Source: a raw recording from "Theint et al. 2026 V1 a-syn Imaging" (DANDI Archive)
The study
The authors inject alpha-synuclein pre-formed fibrils, which seed aggregates, or a control solution into primary visual cortex (V1) of Thy1-jRGECO1a mice, and image the awake mice through a cranial window over the following months, as a model related to Lewy body dementia.

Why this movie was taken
It is one of many recordings, made either of spontaneous activity or during drifting gratings. Here mouse 329 is awake and head-fixed in front of a black screen, 5 months after injection; the file does not say which injection it received. Two-photon imaging, upper layers of V1, 200 µm deep. jRGECO1a (shown in grey) brightens when neurons and their processes fire; it does not report aggregates. Left: fluorescence. Right: rise above baseline (dF/F, each pixel's 30th percentile in this clip), 0 to +70%; faint flickering grain is photon noise. Pixels 1.1 µm, each panel about 410 µm wide. The clip is 59.6 s, 150 frames 0.4 s apart, each averaging 4 raw frames, cut from 3000 raw frames; brief events are blurred. Frames are rigidly aligned; motion in depth and bleaching are uncorrected. No stimulus times. The view may be rotated or mirrored.

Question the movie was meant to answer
Without a visual stimulus, which cells or processes change in brightness, where, how often, and are they active together or separately?

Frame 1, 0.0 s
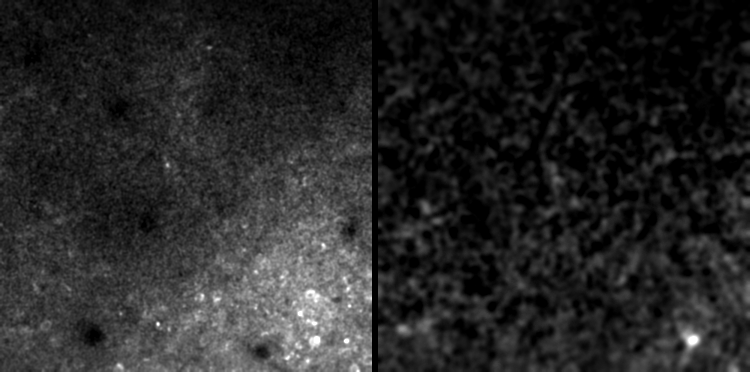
This is the upper cortex of an awake mouse, where excitatory pyramidal neurons and the mesh of dendrites and axons around them carry jRGECO1a. In Thy1 lines, only a subset of pyramidal cells usually expresses the sensor. When a neuron spikes, calcium enters through voltage-gated channels and the sensor brightens within tens of milliseconds. In V1 cells of Thy1-jRGECO1a mice it then half-decays in about 0.11–0.18 s (PMC6181368), so a brief burst can be mostly gone one 0.4 s frame later. With the mouse facing a black screen, firing should reflect recurrent cortical input and changes in arousal or movement. The clip asks whether cells fire singly or together; it cannot show aggregates or reveal which injection was given.

Labelled cell bodies and small, very bright spots cluster in one corner, some cells as rings because the sensor is largely kept out of the nucleus. Some spots may be sensor trapped in lysosomes, as reported for these lines (PMC6181368). Elsewhere there is mostly dim neuropil, and the round dark gaps are probably blood vessels that absorb light and lack sensor.

The network is mostly quiet now. One compact, soma-sized structure in the cluster is well above its baseline, with a faint extension that may be a dendrite, while its bright neighbours are not. It is probably one neuron firing on its own, already active when the clip begins, so its onset is unseen.

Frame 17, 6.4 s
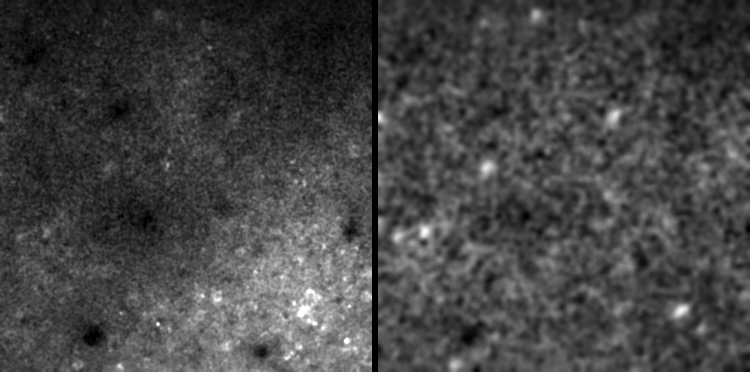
The network moves from isolated firing to brief, widespread activity in which different neurons take turns. The first active neuron falls to under half its signal by 0.4 s and to near its surroundings by 1.2 s, which supports a spike-driven calcium transient. Two other cluster neurons about 75 µm apart brighten at 0.4 s, and a third, beside a vessel, joins at 0.8 s as the neuropil briefly rises. A cell at the field edge peaks at 1.2 s. One of the 0.4 s pair then fires again, strongly, at 1.6 and 2.0 s while the mesh is almost quiet, and by 3.2 s the tissue is nearly silent.

The neuropil then rises across the field at 4.0–4.8 s, falls by 5.2 s as a ring-shaped neuron beside a vessel brightens, and reaches a higher peak at 6.4 s. Several scattered, soma-sized spots are active with this last rise, mostly outside the bright cluster and different from those at 4.4 s. So the dim region also contains responsive neurons.

Shared recurrent or arousal-related input probably lifts many axons and dendrites together while only a few somata fire strongly. Small bright spots that do not fire keep nearly the same brightness between the quiet and the rise, so a large focal shift is unlikely to explain it.

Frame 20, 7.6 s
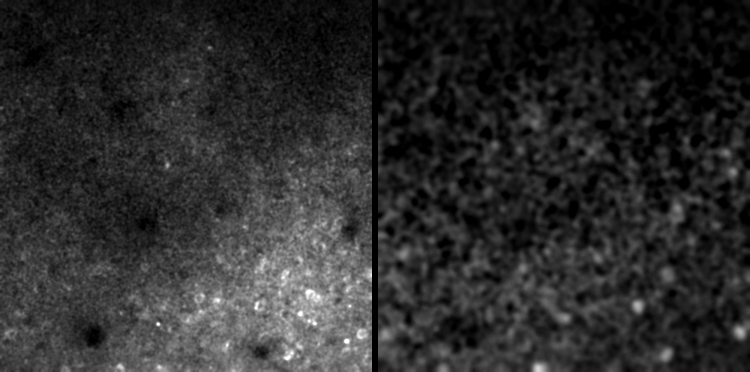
The shared activity subsides, and the brightest signals move to neurons in and around the labelled cluster. The neuropil falls to less than half over about 1.2 s, with the cluster side fading late. This decline fits jRGECO1a fading as calcium is pumped out of many axons and dendrites while a common input tapers.

The scattered somata active at 6.4 s behave differently from one another: most are nearly gone one frame later, one keeps about half its signal, and one in the dim region stays almost as bright before disappearing at 7.2 s. With the fast sensor decay known for these mice, single short bursts can vanish in one frame, whereas the longer signal suggests further spikes. By 7.2 s another set has brightened along the cluster side, and at least three cells are bright at 7.6 s. Some match ring-shaped cell bodies that were indistinct at 6.4 s and now stand out, as expected when a cell's cytoplasm fills with calcium-bound sensor and the mesh around it dims.

The cluster's fixed bright spots and main ring stay put, so sequential firing is the simpler reading. Slight movement in depth cannot be excluded.

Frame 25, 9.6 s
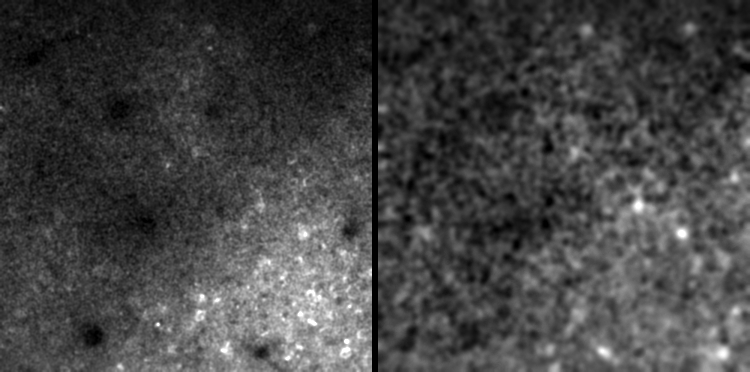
Single neurons now fire against a lower background, and then shared activity builds again. At 8.0 s the neuropil is at a local low, still mildly raised, while one soma at the margin of the labelled cluster lights up through 8.4 s. A cell at the field edge, already weakly active, jumps at 8.4 s, probably from additional spikes. Both have largely faded by 8.8 s, as expected when calcium is cleared after a short burst.

From 8.8 s another cluster-side neuron and one in the dim region fire, each visible for two frames. A ring-shaped neuron joins at 9.2 s, then two somata about 60 µm apart at 9.6 s, one with a thin extension that may be a dendrite. The neuropil climbs meanwhile to nearly the height reached at 6.4 s, most on the cluster side, probably as common input recruits many processes.

Through these events, neighbouring rings and small bright spots stay in view at nearly constant brightness, so depth motion explains them poorly and turn-taking among neurons is well supported here.

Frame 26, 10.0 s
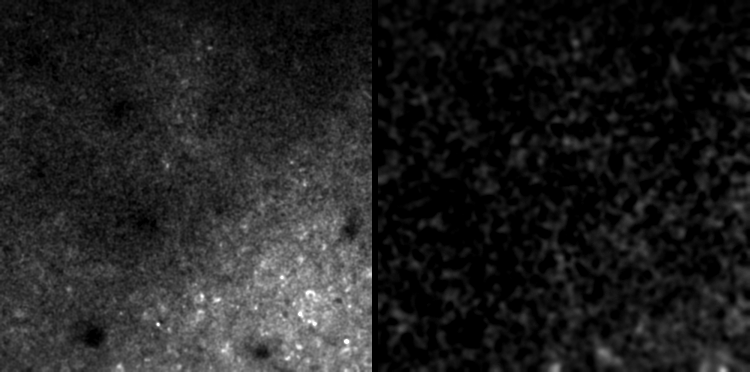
The broad activity collapses within a single 0.4 s frame, leaving the field nearly silent, probably because a common input stops. The neuropil drops everywhere at once to about a fifth of its 9.6 s height. The two somata about 60 µm apart fall to a quarter to a third. This speed is close to what calcium clearance alone should give: at the 0.11–0.18 s half-decay measured in Thy1-jRGECO1a cells (PMC6181368), roughly a tenth to a fifth of a signal would remain one frame later if no new spikes followed. A few patches along the cluster-side edge stay weakly raised, two of them where cells were bright at 9.6 s, so their signal is probably residual calcium; one further edge cell brightens a little.

The cell bodies that have disappeared from the raw fluorescence, including one in the upper part of the cluster, are those that were active at 9.6 s. The main ring and the small fixed bright spots look the same in both frames, and other rings stand out mainly because the mesh around them has dimmed. A large focal shift is therefore unlikely, although slight movement cannot be excluded.

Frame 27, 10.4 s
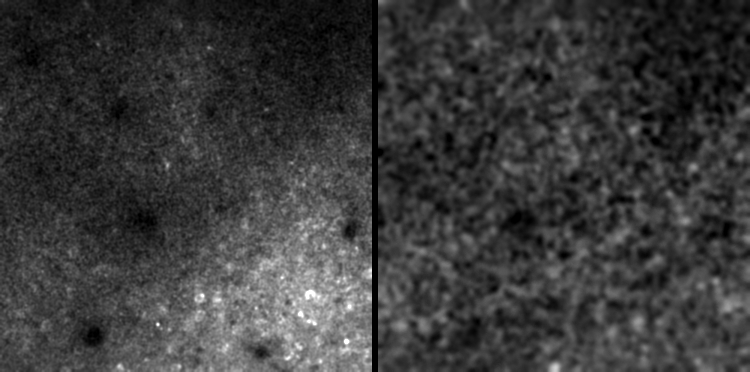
The neuropil becomes active again across most of the field within one 0.4 s frame, with almost no cell bodies firing strongly. The rise is widespread and reaches about four-fifths of the 9.6 s peak, weakest in the dim corner farthest along the field from the labelled cluster. This probably reflects calcium entering many axons and dendrites at once as shared recurrent or arousal-related input arrives. Most of the firing behind it could come from cells outside this plane, including layer 5 cells, which typically express more sensor than layer 2/3 cells in these lines (PMC6181368).

Light from out-of-focus processes probably contributes too, since fluorescence also rises inside some of the dark vessel gaps; dF/F therefore overstates how local the signal is. The main rings and fixed spots in the cluster keep their average brightness, which argues against a large focal shift, but some small spots change, so slight motion may contribute.

Of the edge patches left at 10.0 s, one soma-sized spot strengthens a little while the others sink toward the raised background, consistent with residual calcium being cleared in those.

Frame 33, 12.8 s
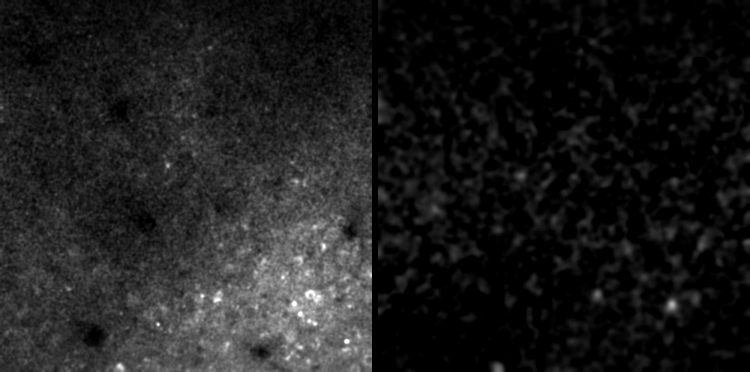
Different pyramidal neurons light up in turn while the mesh around them rises and falls twice. The neuropil stays raised until 11.2 s, sinks by 11.6–12.0 s, rises at 12.4 s and is almost silent at 12.8 s. At 10.8 s three separated somata brighten; at 11.2 s others do, including one beside a vessel. The field-edge cell still lit at 10.4 s dims, then brightens at 11.2 s, stays as bright at 11.6 s and has halved by 12.0 s, so it probably kept spiking before its calcium was cleared.

At 12.0 s two cluster-margin neurons are active, both already faint at 11.6 s; by 12.4 s the active set has changed again and includes a soma in the dim region. A ring-shaped neuron active then persists weakly at 12.8 s, when another about 80 µm away joins it.

This favours sparse, mostly separate firing over a synchronous ensemble, probably under shared input. Several cells vanish within one frame, which the fast decay of the sensor in these mice can explain. Streaks along the scan lines at 10.8 s show a brief movement, but the main rings stay in view, so it probably accounts for little of the changing set.

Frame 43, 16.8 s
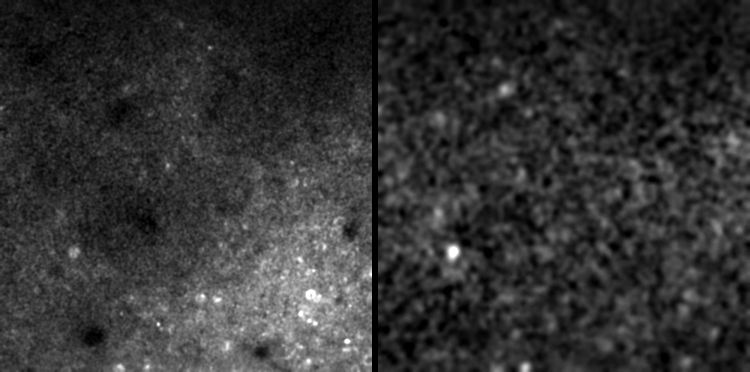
The network has several short shared rises, and one neuron far from the labelled cluster gives the strongest soma response in the two largest of them. At 13.2 s the neuropil rises as this dim-region soma and a neuron at the cluster margin fire, the latter halving by 13.6 s and fading over the next 0.8 s as calcium clearance would. Several neighbouring soma-sized spots at the margin follow at 13.6 s and are mostly gone at 14.0 s, when weaker spots deeper in the cluster appear. Such brief local co-activity is probably shared firing.

A second rise builds from 14.8 s, peaks at 15.2 s and fades. Two cluster-side neurons about 35 µm apart near a vessel are active at its peak; one is nearly gone by 15.6 s while the other stays active until 16.0 s, as the neuropil goes almost silent, so it probably keeps spiking beyond the common drive.

The mesh reaches a low at 16.4 s, then calcium rises within one frame by 16.8 s, including in the dim region, where the same soma as at 13.2 s stands out again in raw fluorescence too, probably from a new burst of spikes. Weaker spots accompany it. The main ring-shaped neurons stay in view, so depth motion probably explains little.

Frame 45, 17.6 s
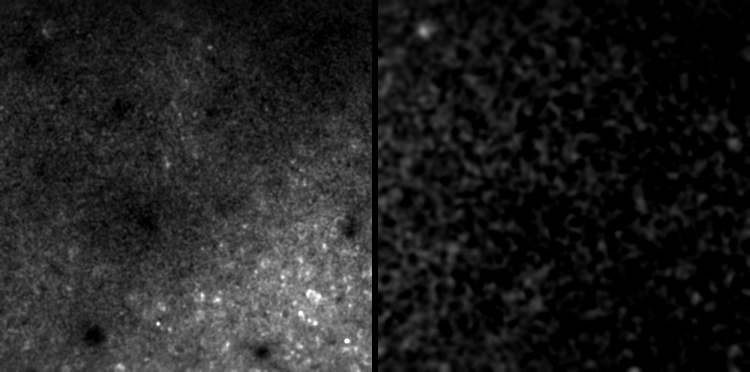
The shared activity ends abruptly, and the few neurons now raised above baseline are scattered. The neuropil drops across the whole field within 0.4 s, and by 17.6 s it is lowest on the cluster side, with a faint residue on the opposite side.

The strongly active soma in the dim region falls to about a third at 17.2 s and keeps a weak signal at 17.6 s, a graded decline that supports a burst followed by calcium clearance. One of two active cells at the field edge nearly disappears while its neighbour strengthens before fading. With the fast sensor decay of these mice (half in 0.11–0.18 s, PMC6181368), neither these losses nor the neuropil drop requires a focal shift, and the fixed bright spots keep their brightness.

A soma-sized spot along the cluster-side edge brightens at 17.2 s and lingers dimly at 17.6 s, another plausible calcium decay. At 17.6 s a ring-shaped cell brightens in the corner opposite the cluster, in raw fluorescence too. It is probably firing alone, though one frame cannot exclude slight movement.

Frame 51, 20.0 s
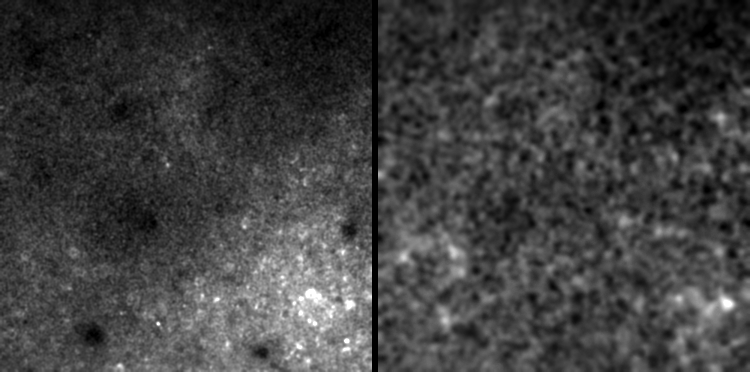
The network stays almost silent for about 1.6 s, then one neuron fires strongly just ahead of the largest field-wide rise in this interval. The corner cell seen at 17.6 s is nearly gone at 18.0 s, as a short burst would be. A field-edge neuron is active at 18.0 and 18.4 s and largely gone by 18.8 s, against quiet neuropil and a stable cluster, so it probably fires independently, with calcium cleared afterwards.

At 19.6 s a compact soma on the cluster side lights up, in raw fluorescence too, while the main rings hold, which favours a spike burst over a focal shift. The same site was active at 0.4–0.8 and 9.6 s, so this is probably one repeatedly firing neuron. The neuropil rises modestly with it and strongly at 20.0 s, even in the dim region, as a different soma about 90 µm away and several weaker spots brighten.

Shared input could drive this rise. The first soma keeps only about a quarter of its signal one frame later, a decay the sensor can produce after a burst ends, so the handover between neurons is probably real. Slight movement may still blur some rings.

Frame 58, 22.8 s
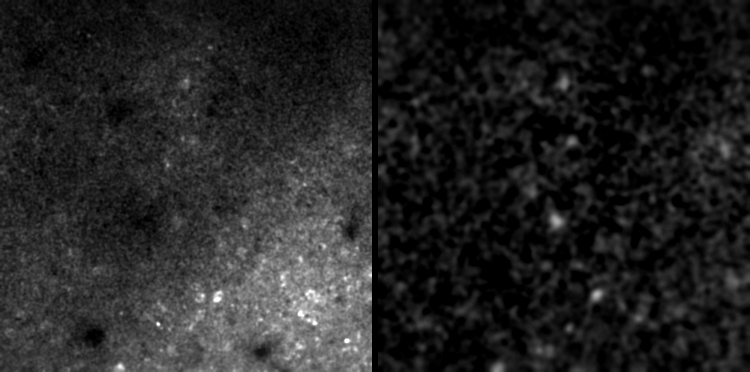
The network holds its shared activity for more than two seconds, then falls toward quiet, and several neurons show the rise and decay expected of real firing. The neuropil stays high from 20.0 s, peaks at 21.2 s, most on the cluster side, dips at 21.6 s, recovers at 22.0 s and is much lower by 22.8 s. This looks like a prolonged or repeated common input rather than one brief volley.

One soma outside the labelled cluster is weakly active at 20.0 and 20.4 s, peaks at 20.8 s and is gone by 21.6 s, as if successive spikes added calcium that was then cleared; it lies at the site that fired at 13.2 and 16.8 s. At 20.4 s a strongly active cell near a vessel and one of a close pair beside another vessel both leave weaker traces at 20.8 s. A cluster cell bright at 21.2 s and another at 21.6 s each follow briefly.

One dim-region soma active at 22.0 s fades over the next 0.8 s, while another appears at 22.4 s and brightens as the mesh falls, so its firing probably does not simply follow the common drive. Scan-line streaks at 22.0 s suggest a short movement, which may change how sharp some rings look.

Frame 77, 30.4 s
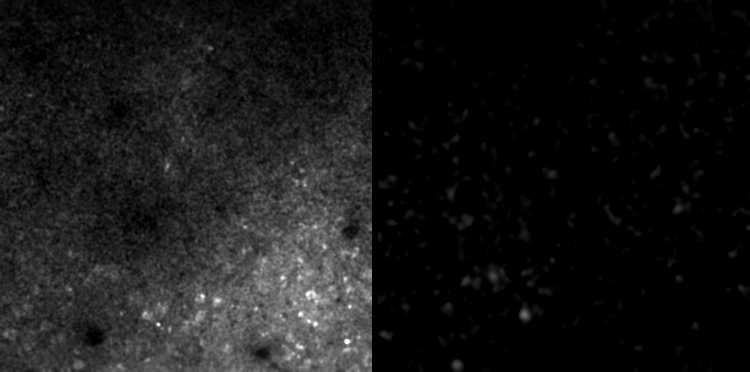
The network rises together three times, then sinks to its quietest state so far, while small, changing groups of neurons fire along the way. The neuropil is broadly raised at 23.6–24.0 s, again at 24.8 s and again at 26.8–27.6 s, dim region included, probably by shared input. It is nearly silent from 28.4 to 30.4 s. Low arousal could explain this. Bleaching or defocus is less likely, since fixed bright spots are as bright at 30.4 s as before.

Some neurons return at the same sites. A dim-region soma is active at 22.8–24.0 s, absent at 24.8 s, strong at 26.0 s, declines over about a second and is strong again at 28.0 s. A neuron beside a vessel about 100 µm away fires at 24.8 s, fades gradually by 26.4 s and fires again at 27.6–28.0 s. These graded repeats support renewed spiking.

At 28.0 s several somata, two of them about 50 µm apart at the cluster margin, are co-active as the mesh falls. One was already weak at 26.4 s and shows again faintly at 29.2 s. The image itself blurs at 29.2 s, and fixed spots lose about a quarter of their brightness, so the mouse probably moved; the elongated soma seen then may be smeared rather than showing a dendrite. By 30.4 s almost nothing is active.

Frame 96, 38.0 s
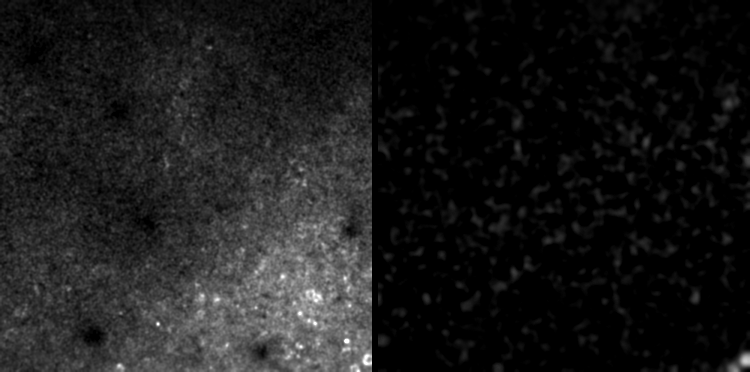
The network leaves its quiet state with the largest group of neurons yet active at once, then falls back. The neuropil stays very low through 34.0 s with only faint lifts, while a ring-shaped neuron at the cluster margin fires at 32.4–32.8 s, largely on its own. At 34.4 s the mesh rises modestly almost everywhere, and two somata about 40 µm apart in the dim region brighten. By 34.8 s about ten somata are active together, in the cluster, the dim region and the opposite corner, spread over more than 350 µm. About as many are raised at 35.2 s, as some fade and others join. The neuropil rise is small, less than half that at 6.4 s, so a shared input probably recruited these cells strongly enough to spike without filling the whole mesh. The cells appear in raw fluorescence while the fixed spots hold, which argues against a focal shift.

By 35.6 s most have faded; a cluster neuron from this group leaves a weaker signal, and one at the far edge of the dim region, which joined at 35.2 s, peaks. Another small set follows at 36.8 s.

At 38.0 s a ring-shaped neuron in the cluster's corner is strongly raised in near silence. Faintly visible as a ring just before, with its neighbours little changed, it is probably firing alone.

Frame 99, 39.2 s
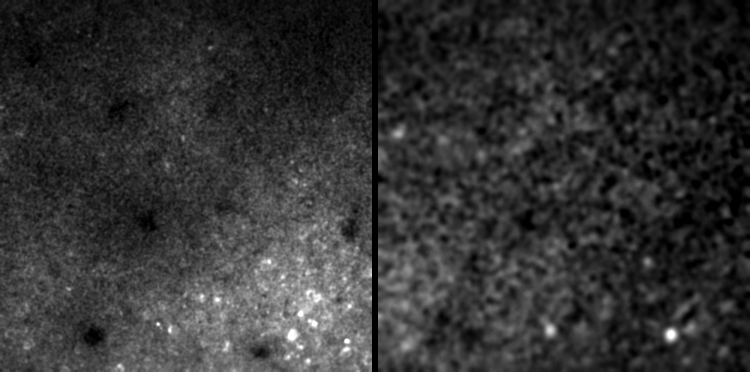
The network climbs out of quiet into another shared rise, strongest on the side away from the labelled cluster. The neuropil lifts faintly at 38.4 s and clearly by 38.8 s, and is still higher at 39.2 s. This build-up over about a second probably reflects recurrent or arousal-related input recruiting many axons and dendrites in turn.

Several neurons join in. A ring-shaped cell at the cluster margin is active only at 38.4 s. At 38.8 s a small group deep in the cluster brightens; one member strengthens by 39.2 s, also in raw fluorescence, while its neighbours weaken, as if it alone kept spiking. A margin neuron and one at the dim region's far edge stay active through both frames, so firing overlaps across separate places without one tight ensemble.

The corner neuron stays strongly active at 38.4 s and drops to a small trace by 38.8 s, as a two-frame burst followed by calcium clearance would. Its ring remains faintly visible at the same place, which fits firing better than a cell leaving the focal plane.

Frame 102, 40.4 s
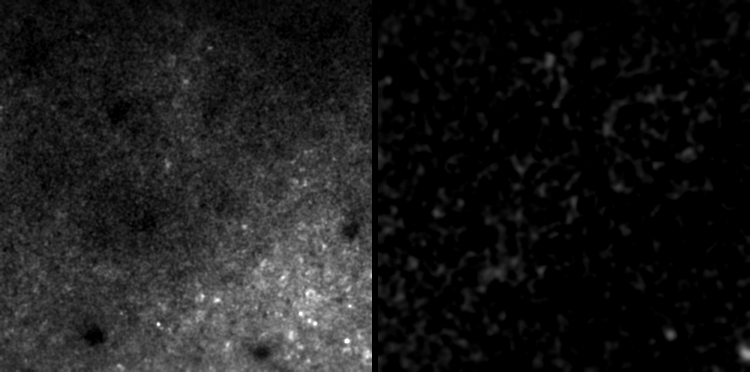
The shared rise ends and the network goes nearly silent, while one cluster neuron gives the clearest rise and decay so far. The neuropil drops most by 39.6 s, keeps a residue on the side away from the cluster at 40.0 s, and is almost at baseline by 40.4 s. This staged fall fits common input stopping and calcium being cleared better than an abrupt focal jump.

The cluster neuron that had been strengthening stays strongly active at 39.6 s while the mesh falls, then dims at 40.0 s and leaves a trace at 40.4 s. It probably kept spiking beyond the common drive, then cleared its calcium over about 0.8 s. The far-edge neuron also fades gradually, but the margin neuron vanishes in one frame.

Other cells follow: one at the cluster margin is active at 39.6 and 40.0 s, a ring-shaped neighbour at 40.0 s only, and one at the field corner from 40.0 s into the silence. The central vessel gap blurs, so slight depth motion may add to these changes.

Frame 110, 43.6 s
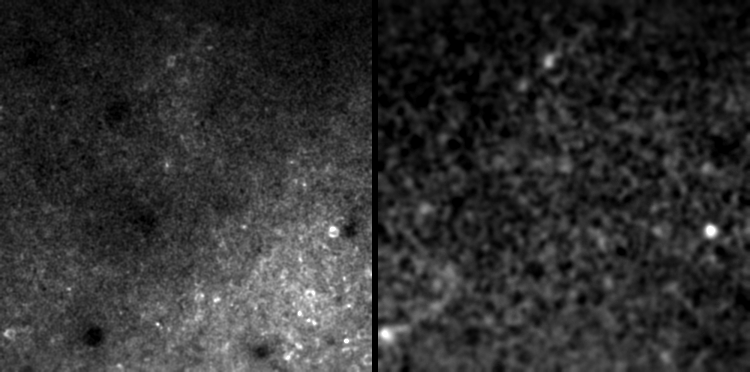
The network stays quiet for almost three seconds, then enters another shared rise in which three widely separated neurons are active. The corner neuron's signal fades by 40.8 s, as calcium clearance would produce. The mesh is near its lowest at 42.0 s, yet two cluster neurons and a weaker margin cell light up. All three are essentially gone at 42.4 s. The fixed spots barely change as they appear, so brief separate bursts are the likelier reading.

The neuropil lifts weakly by 43.2 s, most on the side away from the cluster, then almost everywhere at 43.6 s, probably under shared recurrent or arousal-related input. A ring-shaped neuron beside a vessel now responds most strongly, with another about 370 µm away at the opposite field edge, showing a dendrite-like extension, and a third in the dim region, where a faint spot was present at 40.4 s.

All three also appear in raw fluorescence as the main ring and fixed spots hold, favouring spike bursts. A site beside the same vessel was active at 0.8 s, so the vessel-side neuron has probably fired before.

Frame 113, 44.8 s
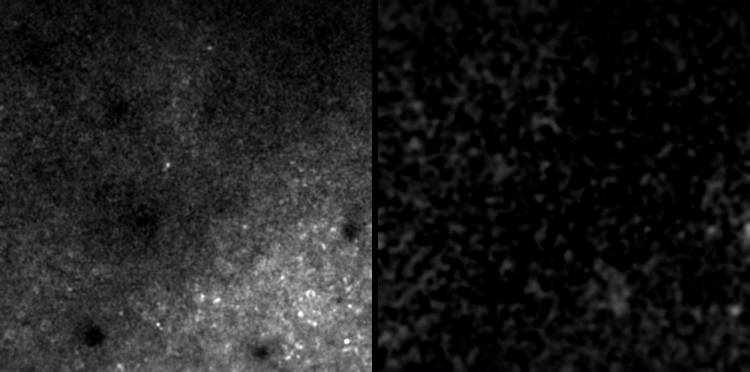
The shared rise lasts about a second and then collapses, while the neurons active within it keep changing. The vessel-side neuron stays strongly active at 44.0 s, falls to under half at 44.4 s and leaves a trace at 44.8 s, which favours continued spiking followed by calcium clearance. The dim-region neuron also lasts through 44.0 s. The opposite-edge neuron with the dendrite-like extension drops to about a seventh in one frame, which is within the range expected after a single short burst, given the sensor's half-decay of 0.11–0.18 s in these mice (PMC6181368).

Two other somata, one outside the cluster near the opposite field edge and one in the cluster corner, are bright at 44.0 s and mostly gone a frame later. At 44.4 s a pair about 50 µm apart in the dim region and a cell near the vessel-side neuron replace them; the last lies at the site active at 0.4, 9.6 and 19.6 s. The neuropil is then already falling on the cluster side, and by 44.8 s it is nearly silent everywhere, probably as common input ends. Slight depth motion may add to this last drop. One spot at the field edge near the vessel outlasts the shared rise.

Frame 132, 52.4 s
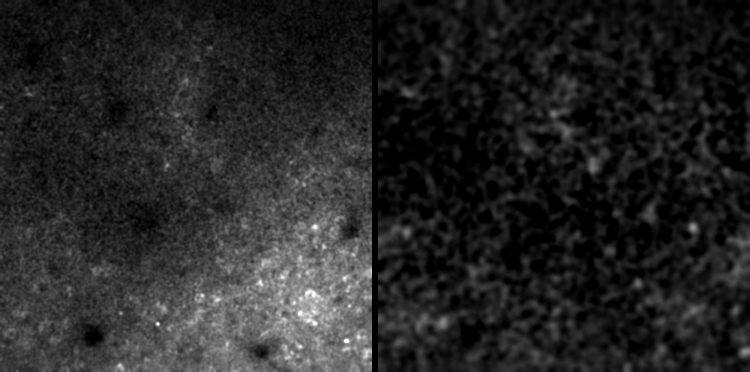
The network fires sparsely in quiet, then passes through a series of short shared rises, with different neurons active at each step. At 46.0 s the neuropil is almost silent, yet two cluster-side neurons stand out as rings in raw fluorescence. One falls by 46.4 s. The other, the vessel-side neuron that led at 43.6 s, strengthens through 46.4 s to a peak at 46.8 s, then drops to a third and is gone by 47.6 s. It probably spiked repeatedly for about a second on its own.

The mesh lifts weakly at 47.2 and 48.0 s, is nearly silent at 48.8 s, and is raised from 49.2 s to a peak at 50.4 s. It rises again at 51.2 s, drops to near quiet at 51.6 s and returns at 52.0 s, probably under repeated recurrent or arousal-related input. Two somata about 55 µm apart fire at 49.2 s. Another at the cluster margin peaks at 50.8 s as the mesh falls, and several scattered cells, including a recurring dim-region soma, are strong at 52.0 s. Common input therefore does not recruit one fixed ensemble.

By 52.4 s the mesh is falling. A weak dim-region spot reappears near its 47.2 s position, perhaps the same neuron firing again. Slight movement may still alter small spots.

